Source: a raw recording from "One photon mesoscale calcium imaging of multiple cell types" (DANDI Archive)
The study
The collection holds one-photon widefield recordings of the dorsal cortex of mice expressing GCaMP6 in excitatory neurons (imaged awake and anaesthetised) or in PV, SOM or VIP inhibitory interneurons (imaged awake), so that cortex-wide activity can be compared across brain states and cell types.

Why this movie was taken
It is one recording of many, not chosen for what it shows, and may be uneventful. Mouse SLC02 is anaesthetised, with GCaMP6 in excitatory neurons; no stimulus or behaviour is recorded. Both hemispheres are seen from above, front at the top. Left: 470 nm fluorescence, vessels dark. Right: 470 nm dF/F minus 395 nm reference dF/F, each against the pixel's median in this clip, from -3.4% (black) to +2.5% (white); brighter means more calcium. The signal is pooled; single cells are not resolved. Vessel-shaped changes and flicker outside the brain are residual blood or movement signals. The 200 frames cover 0 to 59.7 s; each averages three raw frames taken at 10 Hz, so about 0.3 s apart. The right panel is smoothed, with dim and saturated pixels damped. Motion and bleaching are not corrected. Scale is not reliably recorded; the picture may be mirrored.

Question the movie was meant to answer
How does pooled excitatory-neuron calcium vary over time and across the dorsal cortex under anaesthesia, and how do the two hemispheres compare?

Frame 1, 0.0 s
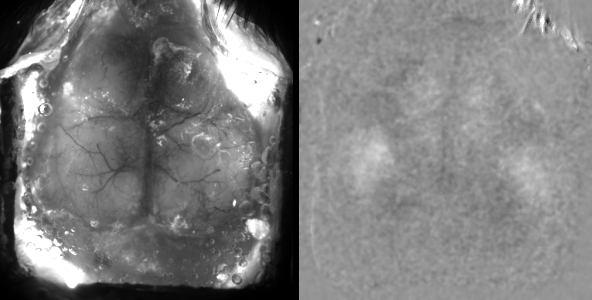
The dorsal cortex is two mirrored sheets of excitatory pyramidal neurons, divided into frontal motor, somatosensory, retrosplenial and visual territories and joined across the midline by callosal axons and shared thalamic drive. When these neurons fire, calcium enters and GCaMP6 brightens; each pixel pools many cell bodies and their neuropil. Arteries and veins branch over both hemispheres and the large midline sinus separates them. Because haemoglobin absorbs the fluorescence, the 395 nm reference is subtracted to reduce blood and movement signals. In other work, anaesthesia replaces the varied activity of waking with slow alternation between depolarised, firing up states and silent down states, often spreading as waves. The recording can show whether such spontaneous events occur here and how closely the hemispheres match.

At this moment the cortex is in a modest, regional and roughly bilateral activation. Calcium is above its clip median in a lateral patch of each hemisphere, probably somatosensory cortex, with a fainter pair in medial frontal cortex, while posteromedial cortex sits near or slightly below baseline. The lateral patches are not exact mirror images: one is more compact, the other more elongated and farther back, perhaps partly because of head tilt or uneven window clarity. One frame cannot tell whether this activity is rising or fading.

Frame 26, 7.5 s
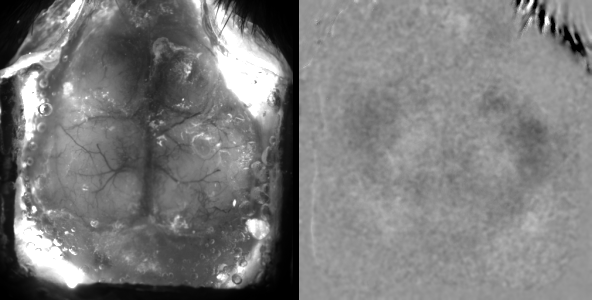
Excitatory populations are switching between regional high- and low-calcium states within 0.3 to 1 s, and most of these patterns are paired across the midline. At 0.3 s medial, probably limb somatosensory, cortex is strongly active on both sides, about 2% above median, with weaker retrosplenial activity. The somatosensory patches fade by 0.9 s while retrosplenial cortex stays active, and by 1.2 s frontolateral, probably motor and anterior somatosensory, cortex is active as posterior, probably visual, cortex drops below its median. Retrosplenial cortex peaks again at 1.8 s, medial patches at 2.4 s and lateral patches at 3.0 s. Anterolateral lows at 4.5 and 5.7 s are separated by lateral and medial activity. At 6.3 s oblique somatosensory bands are active beside a deep paired retrosplenial low, which has largely gone 0.3 s later; by 7.5 s anterolateral cortex is low instead.

This fits local up and down states under anaesthesia, probably coordinated by callosal and thalamic input. Successive territories light in turn, but at 0.3 s sampling a travelling wave cannot be told from separate events. The paired lows are broad and brief rather than vessel-shaped, favouring reduced firing.

Symmetry is incomplete: a medial patch is stronger in one hemisphere at 3.6 s and in the other at 5.1 s. That reversal argues against tilt or window clarity as the sole cause of asymmetry.

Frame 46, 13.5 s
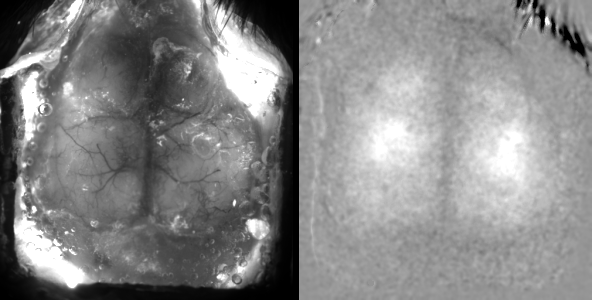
Excitatory populations across much of both hemispheres have joined a strong shared activation, the largest in the frames described so far. It follows weaker activity. Paired medial, probably limb somatosensory, patches rise at 8.4 s as the anterolateral low fades. By 9.6 s activity includes frontal, probably motor, cortex, more clearly in one hemisphere. It weakens by 10.5 s, then rises at 10.8 s into a first broad activation, about 1 to 1.5% above median from frontal to somatosensory cortex on both sides, which decays through 11.4 s and is faint again at 12.6 s. Between 12.9 and 13.2 s calcium climbs abruptly from frontal to posterior cortex on both sides, peaking in somatosensory cortex at 13.5 s.

This near-simultaneous recruitment fits a widespread up state, in which recurrent excitation, callosal axons and thalamic input probably pull many local networks into firing together. The sampling does not reveal where it began.

Retrosplenial cortex stays close to its median for most of this time and joins the two broad activations only weakly, so it is partly decoupled from lateral areas. At 10.5 s a small low flanks the midline, where the nearby sinus may contribute. The somatosensory peak is again farther back in one hemisphere, so a fixed anatomical or optical offset may add to the changing asymmetry.

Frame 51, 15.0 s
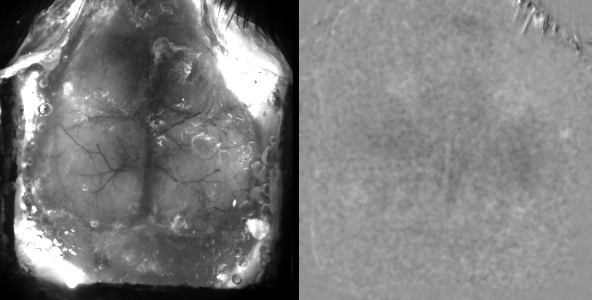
The widespread up state collapses within about 0.6 s, and the excitatory networks that fired most strongly then enter a paired low. Calcium has already fallen across both hemispheres at 13.8 s. By 14.1 s only faint somatosensory and frontal activity remains, while posteromedial, probably retrosplenial, cortex dips below its median. Because GCaMP6 brightness outlasts spiking, firing probably dropped even more abruptly, as when a whole population falls silent together; adaptation currents and inhibition are likely causes, but neither is measured here.

Cortex stays near its median until 14.7 s, then somatosensory cortex drops on both sides by 15.0 s, while frontolateral patches stay slightly raised. This low resembles a regional down state. Delayed blood inflow after strong firing could also darken these sites, but its onset within 0.3 s favours neurons. The low is again farther back in the same hemisphere as the peak was, strengthening the case for a fixed anatomical or optical offset.

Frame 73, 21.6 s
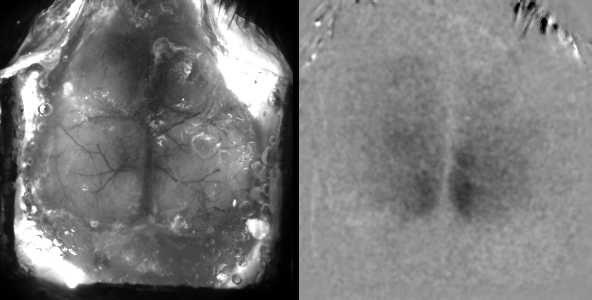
Excitatory networks pass through two more shared up states and a weaker third activation, then, after a pause, fall into a broad down state centred on retrosplenial cortex. At 15.3 s paired posteromedial cortex is weakly active; within one 0.3 s step both hemispheres light up from frontal to posterior cortex, strongest in medial somatosensory cortex and including retrosplenial cortex. This subsides by 16.5 s, returns from 16.8 s in frontal and somatosensory cortex, peaks at 17.1 to 17.4 s and stops by 17.7 s. A smaller paired frontal and lateral activation follows at 19.8 s. A posterolateral, probably visual, patch is clearer in one hemisphere at 20.4 s.

Between 21.3 and 21.6 s calcium falls on both sides, most deeply in retrosplenial cortex and more weakly through medial somatosensory to frontal cortex. Retrosplenial neurons probably lost ongoing firing that is included in their median. The whole fall takes a single 0.3 s step, too fast for delayed blood inflow as its main cause. The midline sinus stays near baseline between the paired lows, so its blood is unlikely to cause them, though tissue blood may add to them.

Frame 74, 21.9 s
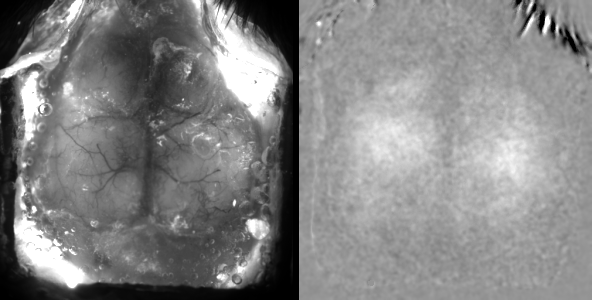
Excitatory networks switch from the broad down state to a shared up state within one 0.3 s step. Calcium rises on both sides of the midline, most strongly above its median in paired lateral patches, probably somatosensory cortex, with weaker activity reaching frontal, probably motor, cortex. Retrosplenial cortex climbs by 2 to 2.5%, about as much as somatosensory cortex, but from a deeper low, so it ends only about 0.6% above its median. It therefore shares the timing and size of the transition but not its final level.

Such abrupt recovery fits silent populations being reignited together, probably by recurrent excitation with thalamic or callosal input. It also strengthens the neuronal reading of the low, because blood volume usually changes over seconds. Fur outside the window shifts at the same time, so some movement may contribute, but the broad, paired pattern is not vessel-shaped.

The somatosensory peak is again farther back in one hemisphere, consistent with the suspected fixed offset. Both sides rise within the same step, so no leading hemisphere can be identified.

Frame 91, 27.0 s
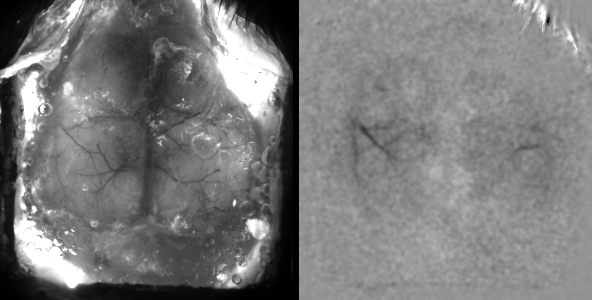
Excitatory networks let the first up state fade, reignite in a second, more posterior one, and then quieten as a probable vascular response emerges. Activity is still broad at 22.8 s, stretching along lateral cortex on both sides, but only faint frontolateral traces remain at 23.7 s. At 24.0 s, within one 0.3 s step, both hemispheres are active again from frontal to posterior cortex, strongest in medial somatosensory cortex, and this time retrosplenial cortex rises at least 1%, so it is more fully recruited. The up state holds for about 1 s, to 24.9 s, one of the longest so far, then decays; weak medial somatosensory and retrosplenial activity outlasts the lateral decline at 26.1 s and is gone or faint by 27.0 s.

Branching surface vessels in lateral cortex on both sides start to darken at about 24.3 s, some 2.4 s after the 21.9 s up state, are darkest near 26 s and remain dark at 27.0 s. Active neurons and astrocytes probably signalled arteries to dilate, adding haemoglobin. The reference falls in the vessels too, but only about half as far as the raw fluorescence, so subtraction leaves a residue. The delay of seconds fits neurovascular coupling, though movement may contribute. The diffuse lateral low at 27.0 s therefore cannot be read as a down state alone.

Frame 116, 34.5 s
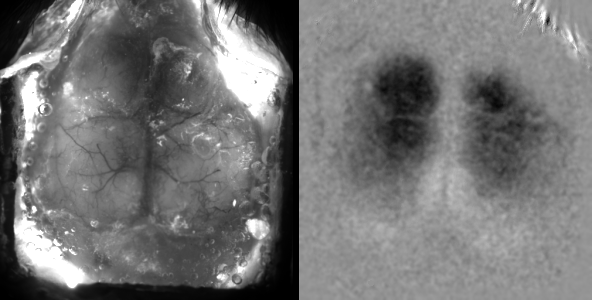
Excitatory networks pass from repeated posterior activations into large, rapid alternation, ending in the deepest frontal and somatosensory low described so far. Calcium rises in medial somatosensory and retrosplenial cortex on both sides at 28.2, 29.1 and 30.3 s, with a brief paired low at 29.7 s. By 30.6 s activity lingers mainly in retrosplenial cortex while frontal cortex starts to dip.

The descent is not smooth. A widespread low at 31.2 s gives way to retrosplenial activity at 31.5 s; at 32.4 s frontal, somatosensory and retrosplenial cortex are all low; by 33.0 s frontal cortex is nearly back at its median and retrosplenial cortex 1.3 to 1.7% above; and by 33.6 s all three are low again. Only at 33.9 to 34.5 s does retrosplenial cortex rise above its median while frontal cortex sinks to nearly 3% below it and medial somatosensory cortex to about 2%. Networks therefore repeatedly lose and regain firing, and retrosplenial cortex sometimes joins and sometimes opposes the rest.

The lateral vessels fade toward baseline while the tissue low deepens, which argues against the earlier vascular response as its main cause there. In frontal cortex, however, the 395 nm reference has itself drifted 1 to 2% down, so added tissue blood probably deepens the slow part of the low, though not its sub-second swings.

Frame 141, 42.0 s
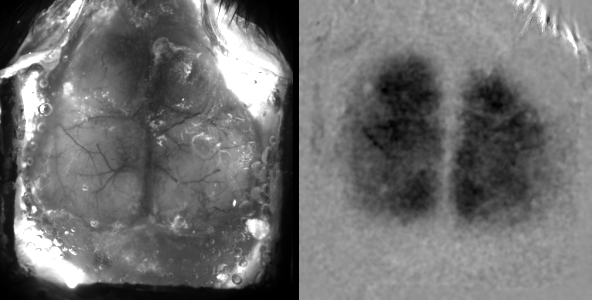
Excitatory networks hold frontal cortex low, show brief regional activity elsewhere, and end in the most widespread low described so far. Retrosplenial cortex drops at 35.1 s and rises beside the midline at 35.7 s. At 36.6 s a first pair of lateral, probably somatosensory, patches lights up for one frame before the low returns. At 38.1 s posteromedial cortex is deepest; at 38.4 s a lateral patch is active in one hemisphere only. Both sides are low again by 39.0 s, so the paired lateral patches of 39.6 s are a separate event. At 40.2 s a compact focus appears in the opposite hemisphere alone, followed at 40.5 s by medial and retrosplenial activity on both sides. Local up states can thus arise on either side within a mostly quiet cortex.

The fur is almost still from 33.6 to 39.9 s while this alternation continues, so movement is not needed to drive it. It does move at 40.5 s.

Branching lateral vessels darken again from 39.6 s, probably through vasodilation. By 42.0 s both hemispheres are low from frontal to retrosplenial cortex. Many populations have probably stopped firing together, but raw frontal fluorescence has fallen about twice as far as the corrected signal, so the reference has fallen too and added tissue blood probably exaggerates the slow depth of the low.

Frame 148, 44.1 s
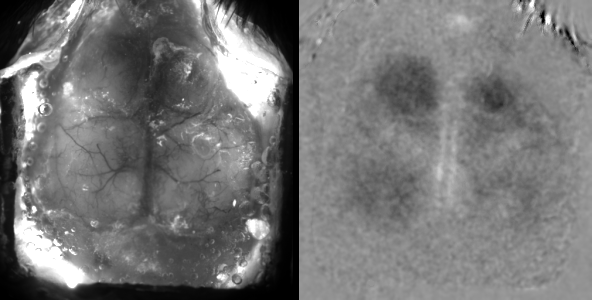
Excitatory networks briefly climb part-way out of the widespread low, fall into the deepest one described so far, then recover within about 0.6 s. At 42.3 s retrosplenial calcium returns almost to its median while somatosensory and frontal cortex stay low. The low deepens there by 42.6 s, reaches posterior cortex again by 43.2 s, and at 43.5 s hits the display floor across much of both hemispheres. This fits a near-global down state in which most ongoing firing is probably lost.

Two processes probably overlap. Raw fluorescence in frontal cortex is 3 to 4% down at 42.3 s, roughly twice the corrected fall, so the reference has dropped and extra tissue blood sets part of the slow depth. The plunge and the recovery, 2 to 5% of raw fluorescence within 0.6 s, are too fast for blood to be the main cause. Lateral vessels, dark at 42.3 s, give way to faintly pale branches at 43.5 s as the tissue falls further.

By 44.1 s somatosensory and retrosplenial cortex are near median, but paired frontal patches remain about 1.6% low. Frontal networks also climb least in raw fluorescence, so they restart less fully, although residual blood adds to their apparent lag. Fur shifts as recovery begins, as at 21.9 s, so movement may contribute, especially to the pale midline streaks.

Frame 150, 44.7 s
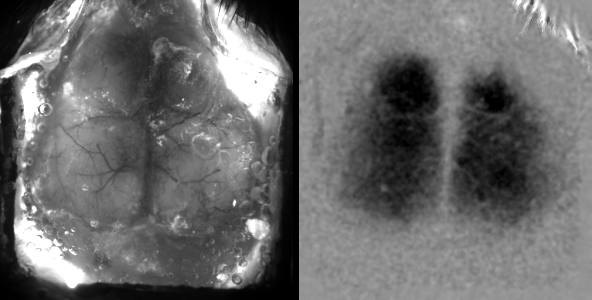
Excitatory networks fail to hold their recovery and fall back together into a near-global down state within 0.6 s, so the return at 44.1 s was only a brief interruption of the low. By 44.4 s calcium has fallen about 1% or more in frontal, somatosensory and posteromedial cortex on both sides alike, and by 44.7 s frontal cortex is near the display floor, with both hemispheres broadly low. Frontal cortex reaches the lowest level because it started lowest, not because it falls first, and no clear wavefront is visible.

The brief restart recruited frontal networks only partly, and recurrent excitation may have been too weak to sustain it. Lingering adaptation or inhibition could explain this, but neither is measured. Retrosplenial cortex beside the midline stays somewhat less low in one hemisphere, so the match is incomplete.

The sinus stays near baseline, and fine vessels look pale against darker tissue. That and the speed favour lost firing over added blood as the cause of this fall, although fur movement around the rebound leaves its size uncertain.

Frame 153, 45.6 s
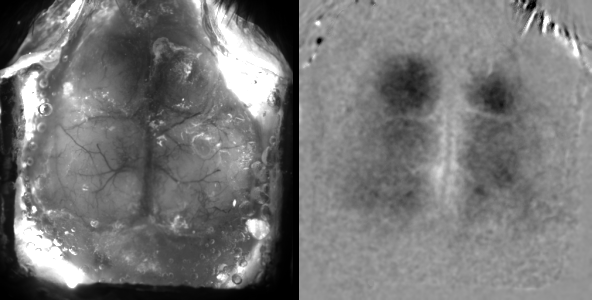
The excitatory networks leave the near-global down state unevenly, with retrosplenial cortex easing first and frontal cortex last. By 45.0 s calcium beside the posterior midline has climbed about half-way back toward its median on both sides, while somatosensory and frontal populations stay low and deepen slightly at 45.3 s. Then, within one 0.3 s step, lateral somatosensory cortex climbs most of the way back, medial somatosensory cortex about half-way, and retrosplenial cortex to within about 0.5% of its median, while the paired frontal patches, still more than 2% low, recover only in part.

This repeats the frontal lag of 44.1 s, so frontal networks may be harder to restart, perhaps because their recurrent or thalamic drive is weaker here. Part of the lag is probably not neuronal: the reference is also still low in frontal cortex, so residual blood holds its signal down. Retrosplenial neurons again follow their own timing.

Fur and window edges shift with the abrupt step, as at 21.9 s and around 44 s. A twitch or deep breath might accompany or even trigger the reactivation, but direction is unknown. Movement probably accounts for the pale midline and transverse vessel streaks; the broad bilateral recovery is harder to explain that way.

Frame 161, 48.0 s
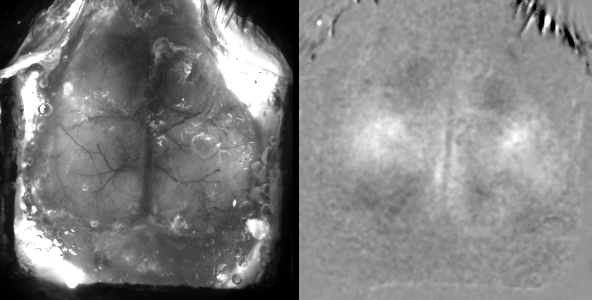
Excitatory networks complete their recovery except in frontal cortex, fall into another near-global down state, then restart from lateral cortex on both sides. At 45.9 s somatosensory cortex is at about its median while the frontal patches are still about 1% low. By 46.5 s calcium is deeply low from frontal to posteromedial cortex. The low persists through 47.4 s, easing beside the posterior midline at 46.8 to 47.1 s before that area drops again.

By 47.7 s paired lateral, probably somatosensory, patches are active and frontal cortex has nearly recovered, while medial somatosensory and posterior cortex remain low. By 48.0 s the peaks lie nearer the midline in both hemispheres. This paired inward shift could be a wave recruiting neighbouring tissue through local excitatory connections, or sequential drive, for example from thalamus, to a lateral and then a more medial site. Frontal cortex now recovers before posterior cortex, so the earlier frontal-last order is not fixed.

Fur moves as the restart begins, strengthening a link between movement and cortical state. Movement may explain the midline streaks, but hardly the paired inward shift.

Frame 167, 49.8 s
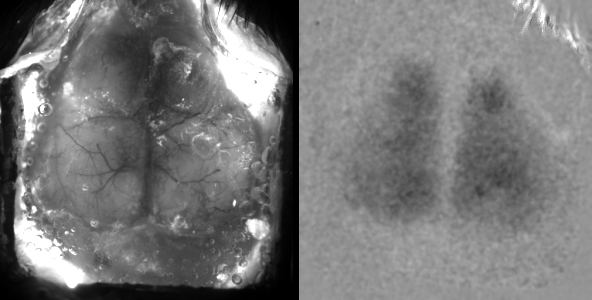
Excitatory networks end one local up state, start a second from lateral cortex about 1.2 s after the first, and then fall together into another widespread down state. At 48.3 s the somatosensory patches have shrunk to faint traces nearer the midline, while paired frontal areas drop sharply, so the frontal recovery did not last. By 48.6 s cortex is broadly low on both sides.

At 48.9 s far-lateral, probably somatosensory, patches ignite in both hemispheres while medial cortex stays low. They persist at 49.2 s, more strongly in one hemisphere, where a weak trace lies nearer the midline at 49.5 s. This partial repeat of the inward shift supports a lateral starting zone with spread that weakens as it meets poorly excitable, probably still adapted, tissue; sequential thalamic drive remains possible.

By 49.8 s both hemispheres are low from frontal to posterior cortex. Such rapid alternation favours firing changes over blood, although movement probably explains the midline streaks at 49.2 s.

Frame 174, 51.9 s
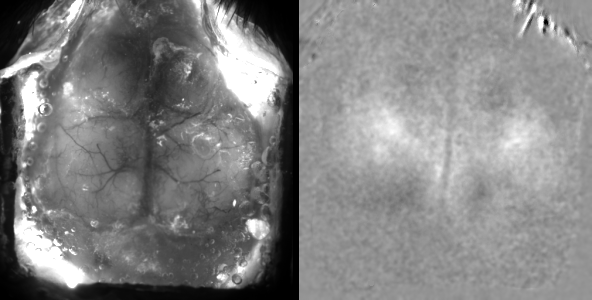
Excitatory networks make a weak recovery, fall back into a widespread down state, then restart from lateral cortex with another paired inward shift. At 50.1 s calcium climbs most of the way back, but by 50.4 s there is only a faint lateral rise, clearer in one hemisphere, while posterior cortex stays low. By 51.0 s both hemispheres are deeply low from frontal to posterior cortex.

At 51.3 s retrosplenial cortex is back at its median and lateral cortex nearly so, frontal cortex has recovered about half-way, and medial somatosensory cortex stays low. Far-lateral, probably somatosensory, patches ignite on both sides at 51.6 s beside this still-quiet medial tissue; by 51.9 s activity is stronger and nearer the midline, with that tissue now recruited. This repeats the shift at 47.7 to 48.0 s and the peaks reach the same medial sites as then, strengthening the case for a recurring sequence from lateral to medial sites, whether by local spread or sequential thalamic drive.

Fur moves at 50.1 and 51.6 s, perhaps with slow breaths, and probably causes the midline streaks. The easing at 51.3 s precedes the second movement, so movement is unlikely to start every recovery.

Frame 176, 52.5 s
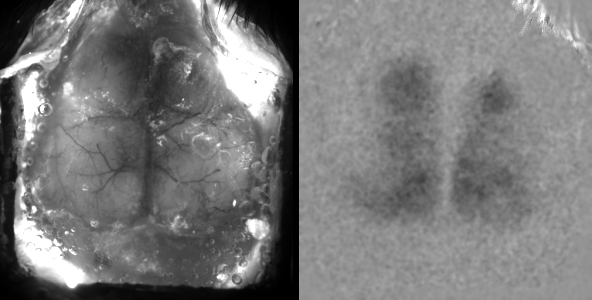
The excitatory networks end the laterally started up state within about 0.6 s, and silence returns first in territories that it barely recruited. By 52.2 s the somatosensory patches are fading roughly in place on both sides, without moving further inward, while paired frontal and posteromedial areas that were already slightly low deepen. By 52.5 s these lows are joined through medial somatosensory cortex along each hemisphere, while lateral cortex returns only to about its median.

The wave-like activation probably stalled because frontal and posterior networks were still poorly excitable, so local recurrent firing could not be sustained. Lateral cortex may look less low because GCaMP fluorescence is still decaying there, or because some neurons continue firing. The extent of the low is well matched across the midline, although the frontal part is more compact in one hemisphere. The sinus stays near baseline and the lows are broad, favouring lost firing over blood.

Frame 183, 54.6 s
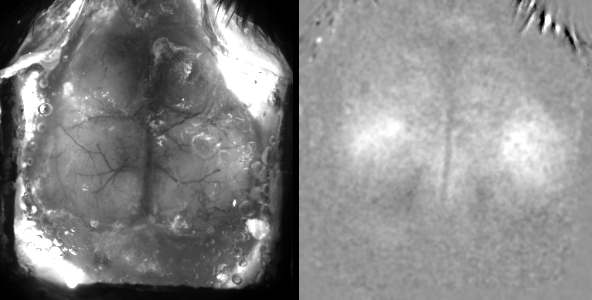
Excitatory networks recover only partly from the last down state, flicker at a small one-sided site, then launch another strong up state from lateral cortex. At 52.8 s somatosensory cortex is back near or just above its median while frontal patches stay low. By 53.1 s a compact, probably somatosensory, patch is active in one hemisphere with only a diffuse counterpart in the other. It weakens at 53.4 s and returns in the same place at 53.7 s. This is also where the inward-shifted activity of 48.0 and 51.9 s peaked on that side, so it is probably a fixed excitable site rather than a passing wavefront.

By 54.0 s lateral patches are strongly active on both sides, and they peak at 54.3 s as posteromedial, including retrosplenial, cortex deepens. Neighbouring territories thus occupy opposite states. By 54.6 s the far-lateral peaks are a little lower but the up state is broader, covering about half of both hemispheres, and is nearer the midline on both sides, more so in one, while the posterior low mostly lifts. This supports lateral initiation followed by medial recruitment, by local spread or sequential thalamic drive.

Movement accompanies several of these changes and probably explains the sinus streaks, but not the opposing regional states.

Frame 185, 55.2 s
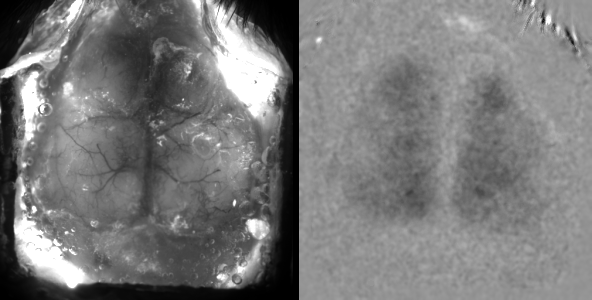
The excitatory networks extinguish the laterally started up state and fall together into another broad down state within 0.6 s. At 54.9 s the far-lateral somatosensory activity has faded on both sides, and what remains lies nearer the midline in both hemispheres. In one it is a compact focus, at the same site that flickered alone at 53.1 and 53.7 s; in the other it is more diffuse. This order is expected if activation travelled inward and its lateral origin quietened first, but a fixed site that simply fires longer would look the same.

By 55.2 s calcium is low from frontal through medial somatosensory to posteromedial, including retrosplenial, cortex in both hemispheres, while far-lateral cortex is only slightly low. This resembles 52.5 s: recently active lateral tissue again looks less silent, through lingering GCaMP fluorescence or some continued firing. Most of the fall occurs in the last 0.3 s, too fast for blood alone, and the midline sinus stays near baseline. Shared loss of recurrent or thalamic drive probably explains the bilateral timing.

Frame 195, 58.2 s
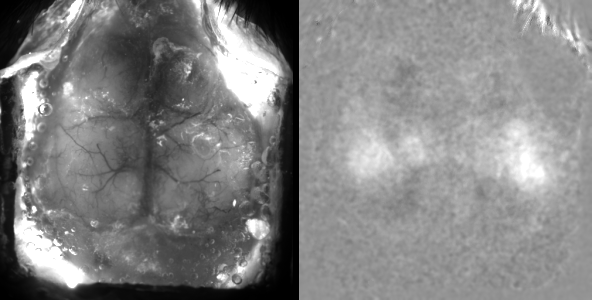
Excitatory networks make three limited restarts from the down state, then launch a strong bilateral up state in somatosensory cortex. At 55.5 to 55.8 s retrosplenial calcium rises about 0.5% above its median beside the posterior midline while frontal and medial somatosensory populations stay low; the rise has gone by 56.1 s. At 56.4 to 56.7 s anterolateral, probably anterior somatosensory, patches are active on both sides, more strongly in one hemisphere, and the frontal low lifts. At 57.0 s both regions are low again, and the posteromedial low is much deeper in one hemisphere, so down states can be lopsided too. Weak paired retrosplenial activity reappears at 57.3 s. No territory recruits the whole cortex.

At 57.9 s lateral patches light up on both sides as posteromedial cortex drops. By 58.2 s they are strong and farther back than at 56.7 s, so the starting zone is not fixed. One hemisphere adds a separate medial, probably limb somatosensory, focus. Long-range cortical or thalamic drive could activate it without continuous spread, though unseen spread remains possible.

The fur hardly moves from 55.5 to 58.2 s, so these regional restarts and the up state itself can begin without visible movement.

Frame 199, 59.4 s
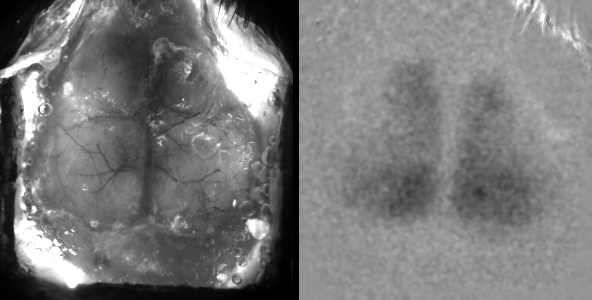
Excitatory networks shift the lateral up state toward the midline, broaden it, then fall together into another broad down state. At 58.5 s the lateral patches weaken while medial somatosensory cortex holds its level and retrosplenial cortex rises, so activity becomes diffuse rather than stopping; fur movement and midline streaks inflate the signal beside the sinus. At 58.8 s somatosensory cortex is strongly active on both sides, medial to the earlier lateral peaks, with weaker frontal activity, in one of the largest shared activations of the recording. Without a clear pause between them, spread of one up state is likelier than a second, separately driven event, though both remain possible.

Activity fades by 59.1 s, with a compact focus outlasting the rest in one hemisphere, at the site that also outlasted the up state at 54.9 s. By 59.4 s calcium is low from frontal to posterior cortex on both sides, most deeply in posteromedial, including retrosplenial, cortex. That territory was only briefly raised at 58.5 s and otherwise near its median; it falls no further in this step than somatosensory cortex but starts from a lower level, so it ends lowest. The steep final fall and near-baseline sinus favour shared loss of firing over blood.

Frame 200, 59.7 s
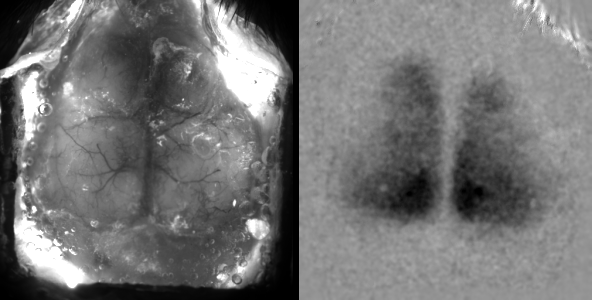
Excitatory networks sink further into the shared down state, and the clip ends before they restart. Calcium falls on both sides mainly where it was already low: posteromedial, including retrosplenial, cortex loses another 1.4 to 1.7% and approaches the display floor, while the weaker low through medial somatosensory to frontal cortex deepens and becomes more continuous. The low deepens largely in place, without an obvious travelling front, as expected if most populations have already stopped firing together and GCaMP fluorescence is still decaying.

Retrosplenial neurons, though not strongly recruited by the preceding up state, thus still had calcium signal to lose, probably from ongoing firing. Tissue blood could add to the depth, but the sinus stays near baseline, no dark vessel branches emerge and the fur hardly changes, so lost firing remains the better explanation.

The hemispheres match closely in timing and retrosplenial depth, although the frontal low is more compact in one, as at 52.5 s. Callosal or common thalamic coupling probably synchronises this silence.

